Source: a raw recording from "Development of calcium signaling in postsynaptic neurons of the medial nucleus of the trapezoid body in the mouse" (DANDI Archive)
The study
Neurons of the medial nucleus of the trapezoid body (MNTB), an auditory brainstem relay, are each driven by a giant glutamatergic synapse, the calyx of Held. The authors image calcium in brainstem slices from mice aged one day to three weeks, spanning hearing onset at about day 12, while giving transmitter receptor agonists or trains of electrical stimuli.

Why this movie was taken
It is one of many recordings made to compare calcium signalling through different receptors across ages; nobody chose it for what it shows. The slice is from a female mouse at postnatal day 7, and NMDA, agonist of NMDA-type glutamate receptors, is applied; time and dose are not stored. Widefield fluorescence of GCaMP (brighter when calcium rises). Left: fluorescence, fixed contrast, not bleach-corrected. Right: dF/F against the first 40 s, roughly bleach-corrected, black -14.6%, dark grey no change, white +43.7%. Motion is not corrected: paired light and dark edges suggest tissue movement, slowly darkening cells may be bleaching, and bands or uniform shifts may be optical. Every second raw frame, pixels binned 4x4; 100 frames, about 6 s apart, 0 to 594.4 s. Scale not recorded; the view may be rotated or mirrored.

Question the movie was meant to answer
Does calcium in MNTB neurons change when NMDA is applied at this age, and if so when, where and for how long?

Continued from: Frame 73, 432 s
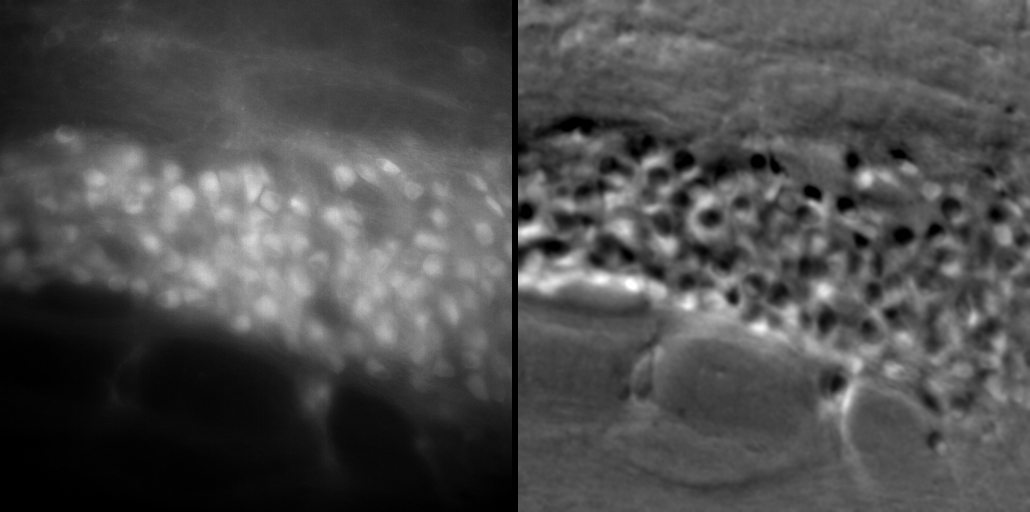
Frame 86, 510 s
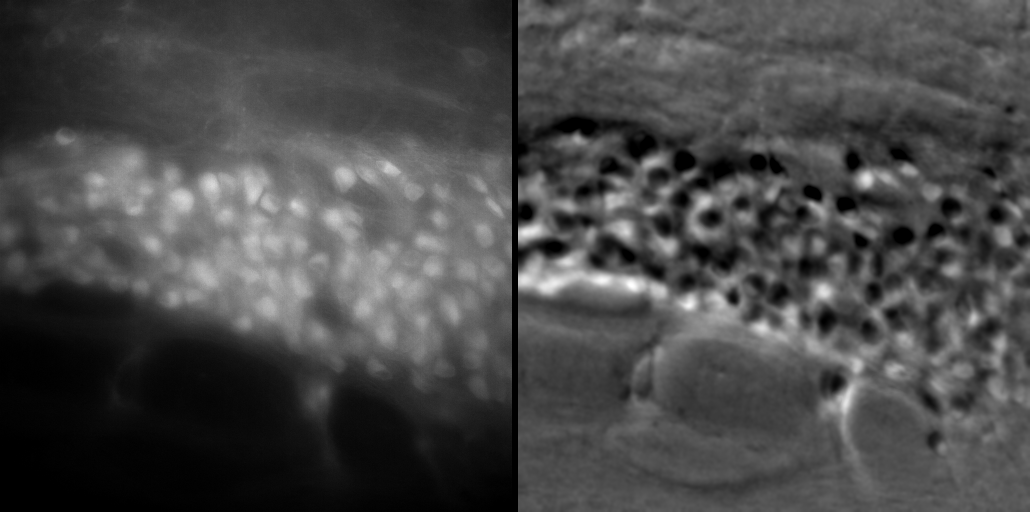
The MNTB neurons come close to their resting signal. Between 432 and 510 s the nucleus declines gradually from just under 5% to about 2% above baseline, with somata and gaps fading together by about 3% and the nearly cell-free tissue by less than 1%. No cell switches state and the same somata stay dark. The steady shared decline is what is expected as pumps and exchangers clear calcium once NMDA washes out or its receptors desensitize.

Bleaching of labelled cells could contribute. It was too slow to detect in the two minutes before the response, however, when the neurons held within about 1% of baseline after the first settling, so it probably does not account for most of the fall since the peak. The slice is still drifting, and defocus keeps somata a few percent below their starting brightness and gaps a few percent above. Those opposite offsets roughly cancel across the nucleus, so its average is a better guide to recovery than any single cell, and the dark somata still cannot be read as calcium below its starting level.

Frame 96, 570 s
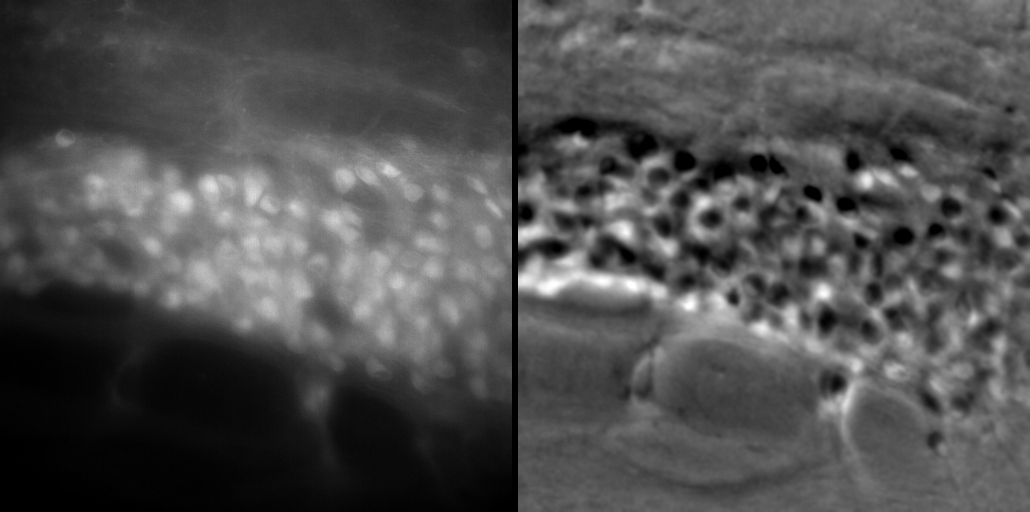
The decline of the MNTB signal halts, and the nucleus brightens slightly instead, from about 2% to 4.5% above baseline. Most of this comes between about 528 and 540 s, after which the level holds to 570 s. Somata and gaps rise together, and so do the bordering tissue, by about 2%, and the nearly unlabelled tissue, by about 1%. The steady drift of the slice pauses over much of the same period.

A small rise shared so widely, with a pause in movement, is probably mechanical or optical. A weak second phase of calcium entry remains possible but is not supported by any cell or group that brightens on its own. The near-complete recovery reached by 510 s therefore still stands as the best estimate of the neurons' state. It fits NMDA washing out or its receptors desensitizing while pumps restore calcium. The cells keep their displaced positions, so any swelling or drift has not visibly reversed.

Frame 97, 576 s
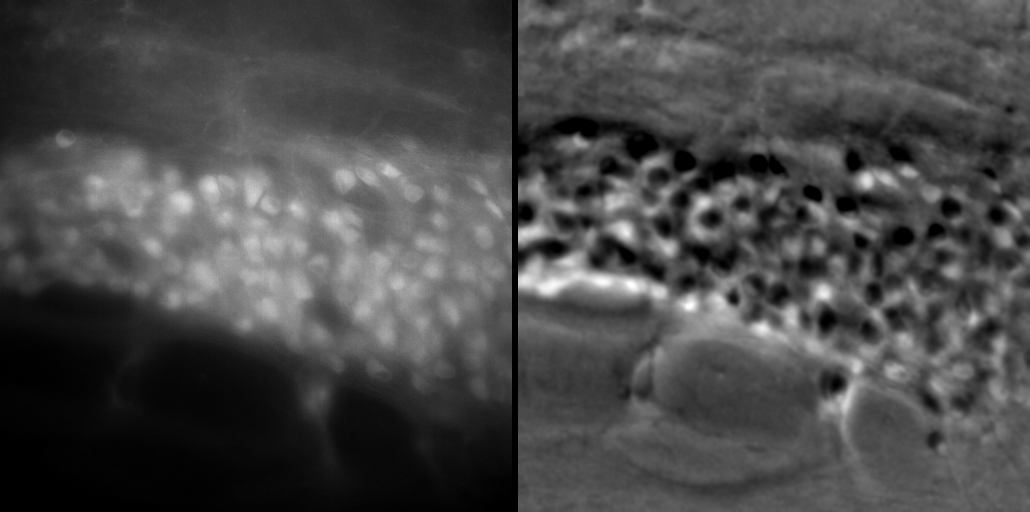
The small late brightening of the MNTB is lost in one step between 570 and 576 s, when the nucleus falls from about 4.5% to 2% above baseline. Somata and gaps drop alike, the dimly labelled border by about 2% and the nearly cell-free tissue by about 1%. The slice moves sideways at the same moment, several times faster than its slow drift. A drop shared with tissue holding little indicator and coinciding with movement is probably mechanical or optical, not calcium suddenly leaving the neurons.

The drop also returns the nucleus to the level it had reached before the brightening, which supports an optical origin for both. About seven minutes after the shared rise began, the neurons are therefore probably near resting calcium, with entry and extrusion again close to balance. Individual cells still cannot be judged, because they have not returned to their baseline positions or focus.

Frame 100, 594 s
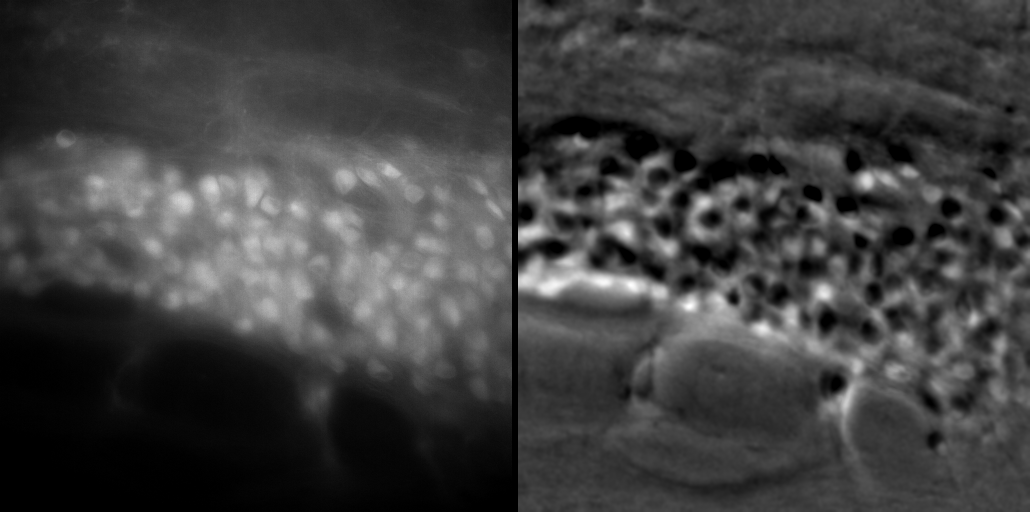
The MNTB neurons end the recording close to where they began: from 576 to 594 s the nucleus settles from about 2% to within 0.5% of its baseline fluorescence. This final darkening reaches the bordering and nearly cell-free tissue too, so much of this last step is probably optical. No cell body fills in or empties, and the same somata stay dark.

For this P7 slice, the evidence that NMDA raised calcium is the rise shared by the whole population of somata and the haze between them, from about 150 s to a plateau of 14-16% at 168-210 s. Its passage from one end to the other fits drug wash-in, with entry through NMDA receptors and probably voltage-gated channels. The average signal then fell over about five minutes and was near baseline by 510 s, so the elevation was probably long but largely reversible. Two later shared brightenings, near 372-402 s and 528-570 s, are probably mechanical or optical. Bleaching or lost focus may have made recovery look more complete than it was, and the dark somata should not be read as calcium below rest.

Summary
MNTB principal neurons are normally driven by the calyx of Held, whose glutamate opens AMPA and NMDA receptors. Applied NMDA bypasses the calyx; calcium can then enter through NMDA receptors and, once cells depolarize, voltage-gated channels, until pumping and buffering match entry. Here the neurons held a steady baseline while the slice drifted slowly. Bordering tissue brightened at 138-150 s. The nucleus followed, from about 2% above baseline at 150 s to 14% at 168 s, led by one end and joined by every soma that could be followed, as expected if drug was soaking in. It stayed at 14-16% until about 210 s, then fell to 10% by 324 s, 8% by 360 s, 5% by 432 s and 2% by 510 s. Two brief rebounds interrupted the fall, at 372-402 s and 528-570 s; both were shared with dim tissue, came as drift paused and ended as the slice moved, so they are probably mechanical or optical. Defocus meanwhile darkened somata and lightened gaps, so dark somata need not mean low calcium.

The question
Yes, calcium very probably rose when NMDA reached the tissue. The rise began at about 150 s, reached a plateau at 168-210 s and involved the whole nucleus, with a lag of a few seconds from one end to the other; somata and neuropil rose together while nearly cell-free tissue changed by about 1-2%. The signal fell to half its peak by about 360 s and was near baseline by 510 s and at the end, so the response lasted roughly four to six minutes and was largely reversible. Application time is unknown, but other P7 NMDA recordings in this dataset rise at a similar time, about 160-200 s, whereas AMPA in the same mouse raised the signal by only about 2-3%. No receptor blocker was used, so NMDA is the likely cause but not proven. Bleaching and lost focus could make recovery look more complete than it was. The strongly contrasted late frames, including 432 and 594 s, are not evidence of a larger response.

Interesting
1. Bordering tissue brightened before the nucleus, and one end of the nucleus led the other. Drug may have arrived from that side, or the border's cells and neuropil may be more sensitive. The order is well supported; its cause is a guess. Reverse the flow direction, add a tracer dye, and repeat with the NMDA receptor blocker APV.

2. Somata blurred after the response began, and the slice never returned to its starting position. Sideways drift ran at the same rate before, during and after the calcium rise, so NMDA did not cause it; the blurring came after the rise and could include neuronal swelling from ion and water entry, or simple loss of focus. Confidence in swelling is low. Image a calcium-insensitive marker in three dimensions, with vehicle, APV and low-chloride controls.

3. Somata responded unequally, from about 6% to 23% at 168-174 s. They could differ in NMDA receptor number, magnesium block, depolarization or synaptic maturity; depth and focus could also explain it. Confidence is low to moderate. Use two-photon, motion-corrected imaging with repeated NMDA pulses, low magnesium and calcium-channel blockers, then record NMDA currents from strong and weak responders.

